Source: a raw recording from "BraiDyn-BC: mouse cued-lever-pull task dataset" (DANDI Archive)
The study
Water-restricted, head-fixed mice learned over 15 sessions to pull a lever with the right forelimb within 1 s of a tone and hold it for a water drop, while the dorsal cortex was imaged.

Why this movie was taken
It is one of many recordings collected to relate cortex-wide activity to movement and learning; it was not chosen for what it shows. Male VGluT1-Cre::Ai162 mouse VG1-GC#78, awake, training day 7. GCaMP6s in excitatory neurons reports population calcium, not single cells, through intact skull. Left panel: blue-excited fluorescence, fixed contrast. Right panel: blue minus violet dF/F against each pixel's 25th percentile in the clip, -8.2% (black) to +33.8% (white); some blood-flow signal remains on vessels. Olfactory bulbs at top, visual cortex at bottom, left hemisphere on the left. Excerpt of 59.4 s, 199 frames, about 0.3 s each (9 raw frames averaged), so the 0.2 s tone is shorter than a frame. Tones: 3.9 s (missed), 11.6 and 26.1 s (successful pulls); water 11.9 and 26.4 s. Other lever-pulling bouts and licks occur throughout, many without a tone. No spatial scale.

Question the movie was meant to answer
Does activity across the dorsal cortex change around tones, lever pulls, licking, water and body movement, and if so where and when?

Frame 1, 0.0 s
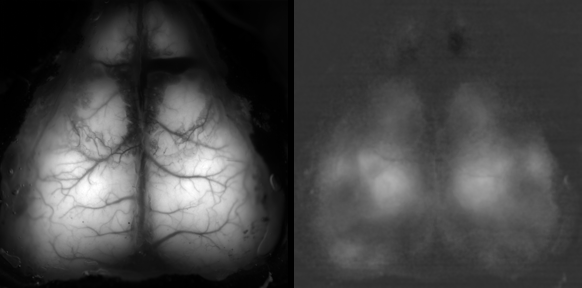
The system is the mouse's dorsal cortex, from secondary and primary motor areas at the front, through the somatosensory body map, to retrosplenial and visual cortex behind, with the olfactory bulbs ahead. Its VGluT1-expressing excitatory neurons carry GCaMP6s. When they fire, calcium enters and the indicator brightens, rising within a few hundred milliseconds and fading more slowly, so each patch sums spikes and dendritic or axonal calcium from many cells. Thalamic input, long-range cortical connections and callosal fibres link the areas, often making both hemispheres rise together. The experiment asks how this network responds as a thirsty animal, midway through training, hears a tone, pulls with the right forelimb (controlled mainly by left motor cortex) and licks for water.

The cortex is already active, almost 4 s before the first tone. Calcium is highest in a nearly symmetrical pair of patches beside the midline, probably limb and trunk somatosensory cortex, with weaker lateral patches and a modest rise in frontal motor areas. Left posterior cortex, probably visual, is also mildly raised, while midline cortex and the bulbs stay near baseline. A lever pull and a lick are recorded in this first fraction of a second, so the bilateral pattern probably reflects that movement and its sensory feedback, although one frame cannot exclude spontaneous activity.

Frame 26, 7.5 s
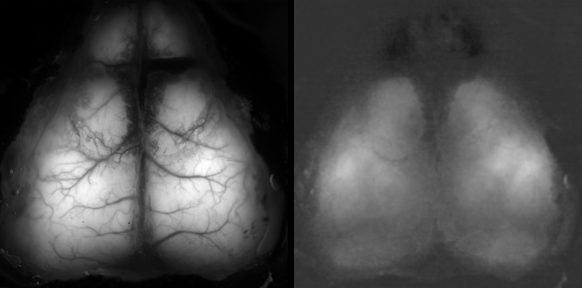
The cortex lets its limb response fade, fires one brief frontal and lateral burst, then holds a long frontal-to-lateral excitation that ends in a lever pull. The limb and trunk patches fade to baseline by 1.8 s. At 1.8 s frontal motor cortex and lateral cortex, probably including whisker areas, jump on both sides by roughly 15 to 20% and mostly fall back within a frame, with no pull or lick recorded; a whisk or twitch is possible.

Frontal cortex stays slightly raised and climbs again by 3.6 s, just before the missed tone, so the tone cannot have started this rise, though it may have added to it. From about 4.5 to 7 s frontal motor areas hold near 15% above baseline while a lateral strip, probably mouth and forelimb sensorimotor cortex, keeps growing on both sides. No lick or pull is recorded until 7.1 s and body movement is low until 6 s, so this is unlikely to be feedback from the task movement. Preparation, whisking or arousal fits better; in other mice motor cortex becomes active about 2 s before a spontaneous limb movement (PMC9671502).

By 7.5 s, with pulling and licking under way, frontal calcium has eased and activity has shifted back into forelimb and face somatosensory cortex, strongest on the right. Visual cortex, low at 3.6 s, is now mildly raised, while the bulbs have dimmed, perhaps from altered sniffing.

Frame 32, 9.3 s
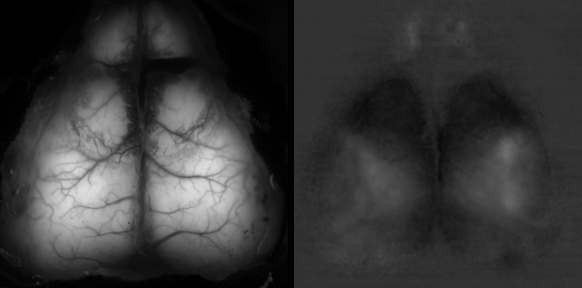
The cortex hands activity from the frontal and lateral areas to the limb and trunk somatosensory map, then quiets from front to back, in step with an uncued bout of lever pulling and licking recorded from 7.1 to 8.0 s. From 7.8 s a compact patch beside the midline stands out on the left, while a larger band on the right peaks at about 8.4 s, just after the bout, and extends backward. The bias sits in the anterior, probably forelimb, part of the map (about 30% on the right against 13% on the left); the patches behind it are nearly equal. Because right somatosensory cortex mainly serves the left body, right-forelimb pulling alone would not explain this. The left limb may brace or move too, although overall body movement is only about average.

Frontal motor cortex fades steadily, then falls below baseline by 9.3 s, when only the somatosensory patches stay clearly raised; visual cortex has also lost its mild rise. Withdrawn excitation and local inhibition could produce this quieting, though leftover blood-volume signal may deepen the frontal dip. The olfactory bulbs reverse their earlier dimming, peaking around 8.4 to 8.7 s before fading, perhaps with a bout of sniffing.

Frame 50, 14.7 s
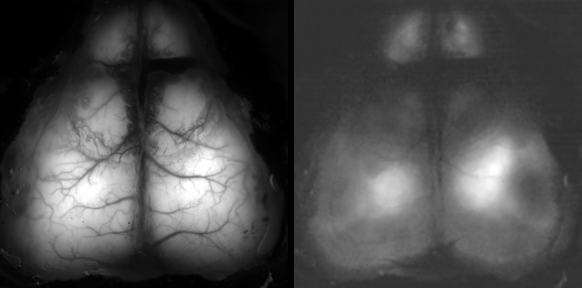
The cortex goes through a trough and a brief burst, then a frontal response around the rewarded pull, then a larger, sustained limb-map response. Almost every area is below baseline at 9.9 s. At 10.2 s frontal motor and lateral somatosensory cortex, strongest in probable right whisker cortex, rise together for about half a second although no tone, pull or lick is recorded, so this pattern needs neither cue nor task movement. By 11.1 s calcium has dropped across most areas, leaving medial frontal cortex, probably secondary motor, near or just above baseline while the animal moves little.

Frontal motor cortex rises on both sides at 11.7 s, right after the 11.6 s tone and as the pull begins, and peaks at 12.0 s. Tone, pull and water are too close together here to separate. The limb patches climb from 12.0 s, dominate by 12.9 s and strengthen until 14.7 s. Pulling and licking are recorded until about 14.2 s and body movement is about 2.5 times average, so continuing movement with sensory feedback explains this better than indicator decay from one pull.

Anterolateral frontal cortex, which in other mice is needed to plan directional licking (PMC10620095), falls below baseline from about 12.9 to 14.1 s, while the animal is licking. Its summed signal therefore does not follow licking once it has begun. The right bias recurs, mainly in probable forelimb cortex, while right whisker cortex stays relatively low; visual cortex and the bulbs rise, perhaps with arousal and sniffing.

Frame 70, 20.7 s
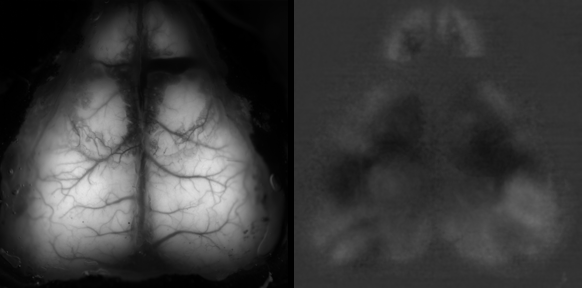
The cortex sustains its limb and trunk response for several more seconds, recruits whisker cortex and the bulbs, then returns quickly to rest. Through 16.8 s the paired limb patches stay high, with the right bias now mostly in the forelimb part, while lateral pockets, probably whisker cortex, remain relatively low on both sides. By 17.7 s those regions join in, most strongly just behind the right pocket by 18.6 s, as visual and retrosplenial cortex rise and the bulbs brighten. Repeated lever pulling (15.2 to 16.6 and 17.7 to 18.7 s) and body movement more than twice average accompany the plateau, so ongoing movement probably drives it. In rodents whisking and sniffing are phase-locked during exploration (PMC4887653), so such a bout may be added to the limb movement.

Anterolateral frontal cortex meanwhile stays near or slightly below baseline, so this is not a uniform arousal increase. The last lick is at 16.6 s, but this region was equally quiet while the animal licked, so its low signal does not simply mark the end of licking.

The bulbs start to fall after 18.3 s and the limb patches collapse from about 18.9 s, just after pulling stops. This fast fall supports continuing activity, rather than slow indicator decay, behind the long plateau. At 20.7 s anterior sensorimotor cortex dips below baseline, but mainly through the blood-flow subtraction, so it has probably returned to rest rather than been suppressed; weak right whisker and left posterior signals remain.

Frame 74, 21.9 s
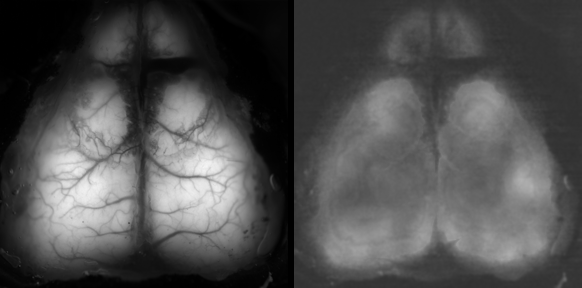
The cortex goes from rest into a near-global excitation within about a second, with no tone for another 4 s. At 21.0 s the limb sensorimotor areas are at their lowest, especially on the right. By 21.3 s anterolateral frontal cortex rises on both sides, alongside visual and retrosplenial cortex, while the limb areas remain low. Anterolateral frontal calcium is strongest at 21.6 s, when activity also extends along both lateral margins.

An uncued bout of lever pulling is recorded from 21.5 s and licking from 21.9 s, so the frontal rise comes with or just before the pull and ahead of the first lick. This fits a self-started action; in other mice anterolateral motor cortex is needed to plan directional licking (PMC10620095). The simultaneous posterior rise suggests arousal as well.

By 21.9 s frontal activity eases and spreads medially, the limb areas climb above baseline, and a right lateral somatosensory patch, probably whisker or face cortex, becomes strongest, perhaps through sensory feedback. The bulbs change little, which argues against a simple brightness shift, although vessel outlines suggest some blood-flow or movement contribution.

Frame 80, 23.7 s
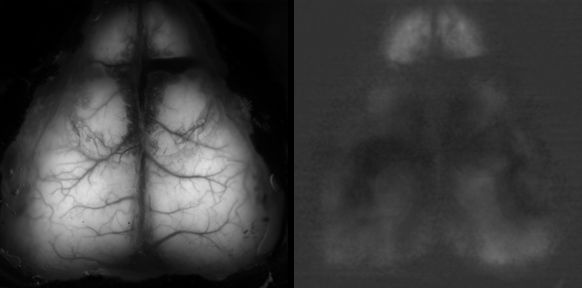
The cortex passes its excitation backward once more, from frontal motor areas to the limb and trunk map, and then falls silent. Because this order also followed the rewarded pull but here unfolds with no tone, it probably belongs to a movement sequence rather than to the cue. Frontal calcium fades from 22.2 s and is at or below baseline by 23.1 s. The right whisker or face patch is lost by 22.5 s, leaving low lateral pockets on both sides. Meanwhile the paired limb patches sharpen, peaking around 22.8 s on the right as two joined foci, perhaps forelimb and hindlimb or trunk.

Visual cortex, strongest on the right around 22.2 to 22.5 s, declines more slowly, perhaps reflecting arousal. The olfactory bulbs rise as the cortex falls and stay raised at 23.7 s, possibly from sniffing. By then most sensorimotor cortex is below baseline, though anterolateral frontal cortex is faintly rising again on both sides, still before the next tone.

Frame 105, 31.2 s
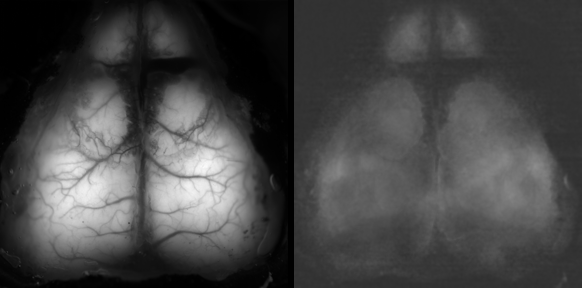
The cortex repeats its frontal-to-limb sequence around the second rewarded pull, fires a separate frontal and lateral burst, shuts down, then rebounds broadly with another uncued bout. At 24.9 s lateral sensorimotor cortex is deeply quiet on both sides, while left visual cortex is raised. Frontal motor cortex rises from 25.2 s and is clearly active by 25.8 s, before the 26.1 s tone, while the limb areas remain low. The tone therefore did not start this activity, which may be preparation for a pull the animal was about to make; the further rise at 26.4 s comes with the pull and water.

By 27.6 s frontal calcium has fallen and the limb patches dominate, moderately right-biased; at 28.8 s they extend anterolaterally around low pockets, probably whisker cortex. Pulling ends at 28.4 s and the limb response is nearly gone by 29.4 s, sooner than after the first reward, as expected if movement and its feedback drive it.

At 29.4 s frontal motor and probable whisker cortex jump together on both sides for about one frame, after the pulling and licking have ended. Almost all cortex is then low at 30.3 s. A new frontal and lateral rise at 30.6 s, with retrosplenial cortex close behind, coincides with the start of recorded pulling; by 31.2 s it is already easing into the limb map, with right lateral somatosensory cortex strongest and some midline vessel signal.

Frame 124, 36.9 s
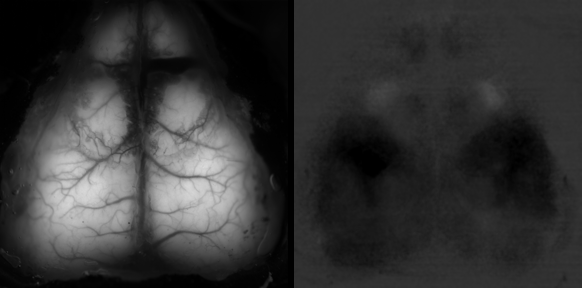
The cortex runs its frontal-to-limb sequence through two uncued bouts of lever pulling (30.6 to 32.2 and 34.3 to 36.1 s), then shuts down, further evidence that the sequence is tied to movement rather than the cue. By 32.1 s the broad excitation has narrowed to limb and trunk patches, right-biased mainly in probable forelimb cortex, which persist at 33.0 s as frontal cortex dips below baseline. At 34.2 s, as pulling restarts, the pattern reverses: frontal motor, retrosplenial and lateral, probably whisker, cortex are raised, while limb and visual areas are low. The limb patches return by 35.1 s, peak at 35.4 s and fade by 36.0 s.

The lateral pockets were low along with the limb map at 33.6 to 33.9 s and lit up as the new bout began, ahead of the limb rise. Whisker cortex therefore probably joins the start of a bout, perhaps because the animal whisks, rather than being released when limb cortex falls silent. The bulbs rise and fall with the limb phase, which could reflect sniffing coupled to movement.

A focus in anterolateral frontal cortex appears on both sides at 36.6 s and is already fading at 36.9 s, as sensorimotor cortex becomes deeply quiet, darkest on the left. In other mouse studies this region plans licking (PMC10620095), so another bout may be starting.

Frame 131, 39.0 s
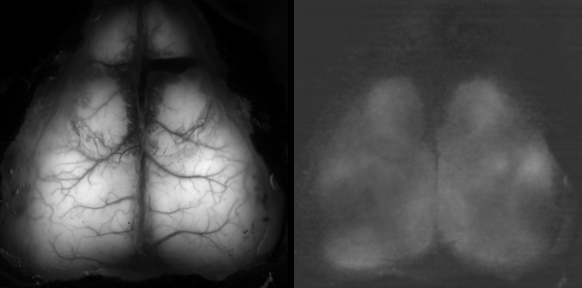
The cortex comes out of a deep trough into another near-global excitation, more than 10 s after the last tone, so the drive is internal or self-initiated. The anterolateral frontal signal I read as a possible bout start nearly vanishes at 37.2 s while limb and lateral somatosensory quieting deepens on both sides, as it does without blood-flow correction. The sustained frontal rise begins at 37.5 s, about 1 s before recorded pulling (38.6 s) and licking (38.7 s), and spreads medially. This long lead fits preparation rather than feedback. By 38.4 to 38.7 s a midline strip into retrosplenial cortex joins it, followed by visual cortex, while the limb areas are still recovering. Long-range frontal connections or ascending arousal could produce this spread, though the sharp dark midline sinus suggests some blood-flow contribution.

By 39.0 s frontal activity eases, and right lateral somatosensory cortex, probably whisker or face, and left visual cortex are strongest. This resembles the rebound near 21.9 s, supporting a recurring motor-then-sensory sequence around pulling and licking. The bulbs dim as frontal cortex rises, then recover, so the cortical rise is not a uniform brightness change.

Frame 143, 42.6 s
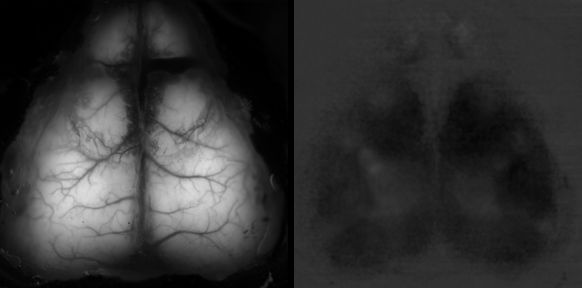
The cortex completes one motor-then-sensory sequence and starts a smaller one, matching two short uncued pulling bouts (38.6 to 39.4 and 41.0 to 42.2 s). By 39.6 s frontal calcium has dropped while nearly symmetrical limb patches and right lateral cortex peak and the bulbs brighten. The limb map fades by 40.2 s and is lost by 40.8 s, when lateral and right visual cortex are low, yet a compact anterolateral frontal focus rises on each side.

This time the frontal signal precedes a renewed response: the focus peaks at 41.1 s, as pulling restarts and a brief run of licks is recorded, and by 41.4 s limb and lateral cortex recover together. In other mouse studies this frontal region is needed to plan licking (PMC10620095), which fits a lick-related restart. Frontal cortex is below baseline by 42.0 s while the limb patches persist, and by 42.6 s, with the bout over, most of the cortex falls below baseline.

The lateral patch lies ahead of the low, probably whisker, pocket, so my "whisker or face" label now favours face or mouth. The bulbs dip at 41.4 s and recover with the limb phase, perhaps through movement-linked sniffing.

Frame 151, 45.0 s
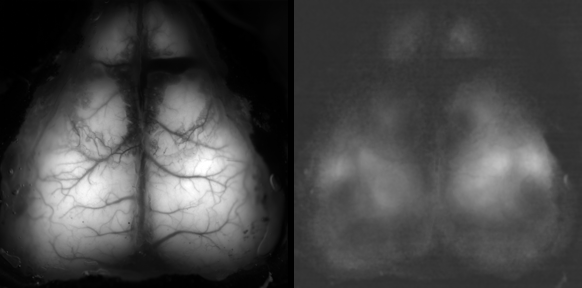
The cortex starts another uncued pulling bout in two steps, a frontal and midline response and then a broader frontal-to-sensory wave with licking. Most areas quieten further at 42.9 s. Pulling is recorded from 43.3 s, and at 43.5 s anterolateral frontal foci, a midline motor strip and retrosplenial cortex rise together while both limb areas stay in a deep trough. Because the lever is already being pulled, this is probably an action-start state rather than a still, waiting one; here the frontal rise does not clearly lead the pull.

That signal weakens at 43.8 s, then a broader frontal wave reaches the right lateral cortex at 44.1 s, as licking begins at 44.2 s, so this wave may belong to licking more than to the pull. By 44.7 s excitation has moved into limb and probable face or mouth cortex, and by 45.0 s the limb patches strengthen, most in right forelimb cortex, as frontal calcium eases. That order is consistent with sensory feedback from a bout that lasts to about 45 s. The bulbs switch from dim to raised only now, again with the limb phase.

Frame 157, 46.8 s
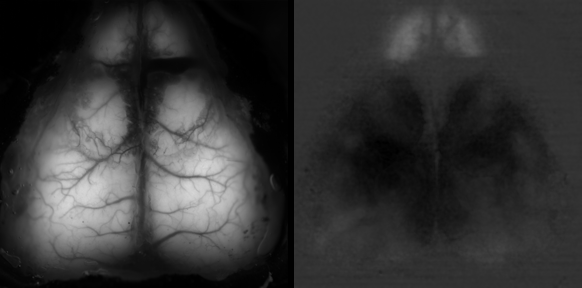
The cortex finishes this uncued sequence with a front-to-back shutdown, as movement drive ending before sensory feedback would predict: licking stops at 45.0 s and pulling at 45.2 s. The limb patches peak around 45.3 s, strongest in the right anterolateral part, probably forelimb cortex, while frontal calcium drains away; anterolateral frontal cortex is below baseline by 45.9 s. The limb map then becomes more symmetrical and by 46.2 s shrinks to oblique bands beside the low, probably whisker, pockets.

By 46.5 s that map has nearly gone, yet weak paired foci appear in anterolateral frontal and more lateral cortex. They last about one frame and fade by 46.8 s as the trough deepens, darkest in left sensorimotor cortex. Like the focus at 36.6 s, this flicker comes as a limb response dies away and no pull or lick accompanies it, so it may mark the end of one bout or an early step toward another. The trough is at least as deep before blood-flow correction, so lost excitation probably explains most of it.

The bulbs peak around 45.9 s and stay raised after the limb map collapses, so they do not simply follow the limb phase as I suggested; sniffing may outlast movement.

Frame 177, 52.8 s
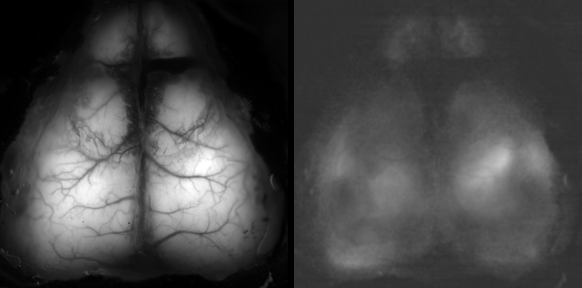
The cortex responds through two uncued pulling bouts (47.2 to 48.9 and 51.8 to 52.9 s) and fires a separate frontal and whisker burst between them. From a cortex-wide low at 47.1 s, limb and lateral cortex recover together by 47.7 s with only weak frontal activity, and by 48.9 s the limb patches dominate, with a modest right forelimb bias. A strong frontal lead is therefore not needed for every bout.

At 49.8 s, about 1 s after pulling and licking stop, frontal cortex and the previously low, probably whisker, pockets jump on both sides while limb cortex quiets. The burst lasts about a frame and has no recorded pull or lick, like those at 1.8, 10.2 and 29.4 s. It is probably a separate event, perhaps a whisk or other unmeasured movement, rather than a reversal of the usual order.

After a limb-centred trough at 50.4 to 50.7 s, frontal cortex climbs from 51.3 s, about half a second before the next pull, and the frontal and lateral pattern peaks at 51.9 s; its sharp frontal edges may partly follow overlying bone. By 52.8 s the usual handover resumes, strongest in probable right forelimb cortex, pointing to left-limb feedback or bracing, with left visual cortex raised.

The bulbs are dim at 47.7 s despite limb activity, weakening any fixed coupling.

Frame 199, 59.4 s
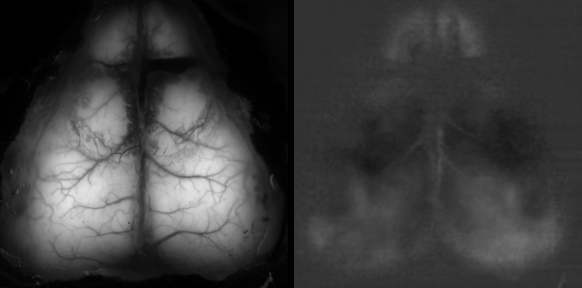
The cortex switches briefly to its frontal, lateral and retrosplenial pattern at 54.0 to 54.3 s, with visual cortex low, as an uncued pulling bout starts at 54.2 s, then builds a prolonged limb and trunk response without a tone or water. Pulling lasts to 57.8 s, licking stops at 55.5 s, and body movement reaches about three times average, the highest of the clip. The long plateau after the first reward therefore does not require reward; sustained movement is enough. On the right, forelimb cortex peaks from about 55.8 s, but by 57.3 s the maximum lies further back and nearer the midline, probably in hindlimb or trunk cortex, with a strong left counterpart. Whole-body movement or postural adjustment fits this better than an isolated pull or left-limb movement.

The bulbs, visual cortex and posterolateral margins also rise, perhaps with sniffing, whisking and arousal, while anterolateral frontal cortex dips slightly below baseline. Bright vessels show that some blood-flow signal remains, and that frontal dip is small enough to come from it.

Between 58.2 and 59.4 s, after pulling stops, the limb map collapses. A brief anterolateral and lateral frontal rise at 58.8 s interrupts the fall. At 59.4 s anterior limb cortex is slightly below baseline, mostly through the blood-flow subtraction, and right posterior cortex and the bulbs are mildly raised. Movement input has probably stopped while sensory or arousal-related activity lingers.

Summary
The dorsal cortex works as linked excitatory areas, with thalamic, long-range and callosal inputs probably recruiting frontal and sensory maps together in both hemispheres. In this movie activity mostly alternated between two bilateral patterns: a frontal and lateral pattern, often with whisker or retrosplenial cortex, and a limb and trunk somatosensory pattern. The limb pattern followed recorded lever pulling closely: every bout had a limb response, peaking during it or within about half a second of its end, and its strength rose and fell with body movement (correlation 0.88 over 2 s bins). Frontal activity usually came first, as at 12.0 s before the limb surge at 12.9 s, 25.2 to 26.4 before 27.6 s, 21.6 before 22.8 s and 38.4 before 39.6 s; the bout at 47.2 s had almost no frontal lead. The two long limb responses (12.9 to about 19 s, rewarded; 54.9 to about 58.2 s, unrewarded) accompanied the longest pulling and strongest body movement. Between bouts the cortex fell to quiet levels (30.3, 37.2, 43.2, 47.1 s) that look much the same without blood-flow correction, so they are probably lost excitation. Baseline is set by the quietest quarter of the clip, so values below it need not mean inhibition.

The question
The movie answers this well for pulling and movement, and only partly for the rest. Limb cortex rose with every recorded bout, cued or not, and licks fell inside nearly all of them, so pulling, licking and body movement cannot be separated. Frontal motor cortex often rose before the lever moved, by about 1 s before the 26.3 and 38.6 s bouts and half a second before 51.8 s. Around the second rewarded tone (26.1 s) and the missed tone (3.9 s) that rise had begun before the tone; around the first rewarded tone (11.6 s) it began just after, within a frame of the pull and water. After the missed tone frontal and lateral activity stayed high for about 3 s with no pull or lick until 7.1 s. Neither cue nor reward is required for any of the patterns. Three tones cannot isolate a tone response, and one session cannot show learning.

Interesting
First, the right hemisphere responded more strongly although the right forelimb pulls. The bias was mainly in probable forelimb cortex (28 against 10% around the first reward) and small in the patches behind it. It varied from nearly threefold to none (38.6 s bout), so a fixed optical or expression difference cannot explain it all. A weaker bias in the same place appeared in this mouse on training days 3 and 15, but three other mice were nearly symmetrical, so it is not general to the task. Left-limb bracing is plausible; I am sure of the bias, unsure of the cause. Tracking both paws would test it.

Second, four brief bursts of frontal and lateral, probably whisker, cortex (1.8, 10.2, 29.4, 49.8 s) rose and largely fell within one or two frames, with no recorded tone, pull or lick. The same regions also joined the start of several bouts (30.6, 34.2, 54.3 s) and stayed relatively low while the limb map was strong. Self-started whisking could explain this; confidence is moderate, because whiskers were not recorded here. Whisker video and whisker-evoked mapping would test it.

Third, anterolateral frontal cortex, needed in other mice to plan directional licking (PMC10620095), was active before or at the start of many bouts but fell below baseline while the animal licked at 13.5 s. Its summed activity may mark starting an action more than performing it. Confidence is moderate, since population calcium can hide a few active cells; cell-resolved recording there during licking would help.

